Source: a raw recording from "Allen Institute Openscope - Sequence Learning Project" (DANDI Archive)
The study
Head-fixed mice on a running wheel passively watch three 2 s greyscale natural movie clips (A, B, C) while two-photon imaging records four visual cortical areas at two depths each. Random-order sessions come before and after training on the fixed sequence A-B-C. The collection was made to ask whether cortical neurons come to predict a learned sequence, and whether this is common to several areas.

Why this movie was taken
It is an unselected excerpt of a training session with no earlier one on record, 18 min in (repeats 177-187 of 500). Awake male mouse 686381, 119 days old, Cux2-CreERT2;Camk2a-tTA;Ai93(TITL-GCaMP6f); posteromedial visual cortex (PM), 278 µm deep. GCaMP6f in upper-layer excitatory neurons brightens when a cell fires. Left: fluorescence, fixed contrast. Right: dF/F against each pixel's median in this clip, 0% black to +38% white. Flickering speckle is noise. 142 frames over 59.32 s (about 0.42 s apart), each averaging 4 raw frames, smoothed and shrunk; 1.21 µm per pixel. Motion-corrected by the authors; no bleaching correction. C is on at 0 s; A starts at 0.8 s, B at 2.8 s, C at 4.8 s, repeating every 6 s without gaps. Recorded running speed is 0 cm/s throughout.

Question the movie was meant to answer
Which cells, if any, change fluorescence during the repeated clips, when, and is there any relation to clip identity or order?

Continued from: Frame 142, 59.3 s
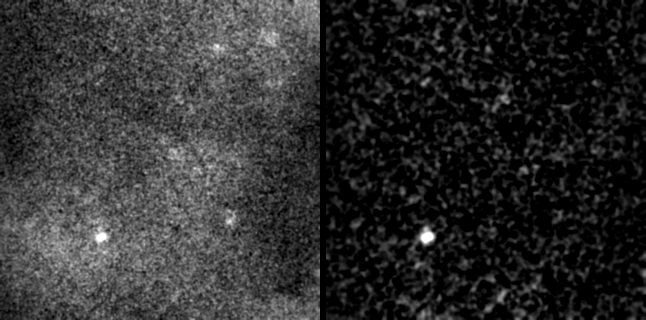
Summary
PM's upper-layer excitatory neurons fired sparsely and mostly one after another in this still, awake mouse. Spiking admits calcium, which brightens GCaMP6f; clearance then dims it, usually within one to three frames. Brief bursts appeared, for example, at 0.8 s, in two lower-right cells at 15.6 s, in a central and a lower-right-border cell at 47.5 s, and in a lower-left cell at 59.3 s. Two cells fired for longer, probably through repeated spiking: an upper-right neuron (about 6.3-9.7 s) and a lower-right one (around 29.0-34, 37.9-39, 42.5-45.4 and 53.0-57.6 s, after a short burst at 17.2 s).

Beneath these bursts, diffuse brightness rose and fell with the clips, high about 0.5-1 s into B and low late in every clip. The swing is almost equal over dark vessel flanks and bright tissue. In a random-order session from the same mouse each clip gives the same time course whatever precedes it, and grey screens are nearly flat. Monitor light reaching the detector is therefore likelier than neuropil calcium or prediction.

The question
The movie answers partly. It shows clearly that some cells change and when: compare the near-quiet 0.0 s frame with 15.6, 47.5 and 59.3 s. Relation to clip identity is present but unreliable. One lower-right soma fired early in B at 9.3, 15.6, 21.5, 45.4 and 57.2 s, five of ten B clips, and never clearly in A or C. A thin upper-right process lit in mid-A at 1.7, 19.8 and 25.2 s, faintly at 49.6 s. The lower-right neuron with the long bouts is not clip-locked: it was silent in A at 49.6 s, and its bouts began in early C, late C or A. Most other cells fired in more than one clip or too rarely to judge. Ten fixed-order cycles without shuffled or omitted clips cannot separate content, order and anticipation.

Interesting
The soma favouring early B fired in half the cycles. Excitatory cells in mouse V1 respond to natural movies in sparse episodes that are precise in time but vary in strength between trials [PMC8397750], so an unreliable PM response to B is plausible. I am fairly sure of the timing, less of the cause, because the cell was picked out from many. Test it across all 500 repeats and in shuffled-order sessions.

The lower-right neuron burst briefly at 17.2 s, then fired in repeated multi-second bouts from 29.0 s. This could reflect slow changes in excitability or arousal. I am fairly sure of the bouts, unsure of the cause. Compare its full-session trace with pupil size.

The thin process appeared in A without a matching burst in the soma it approaches. It may be a dendrite carrying calcium locally, or a branch of another cell. My confidence is moderate for the timing and low for its identity. Faster volumetric imaging with a structural marker would trace it.

Recording with the laser off, or shielding the objective, would confirm the monitor light.

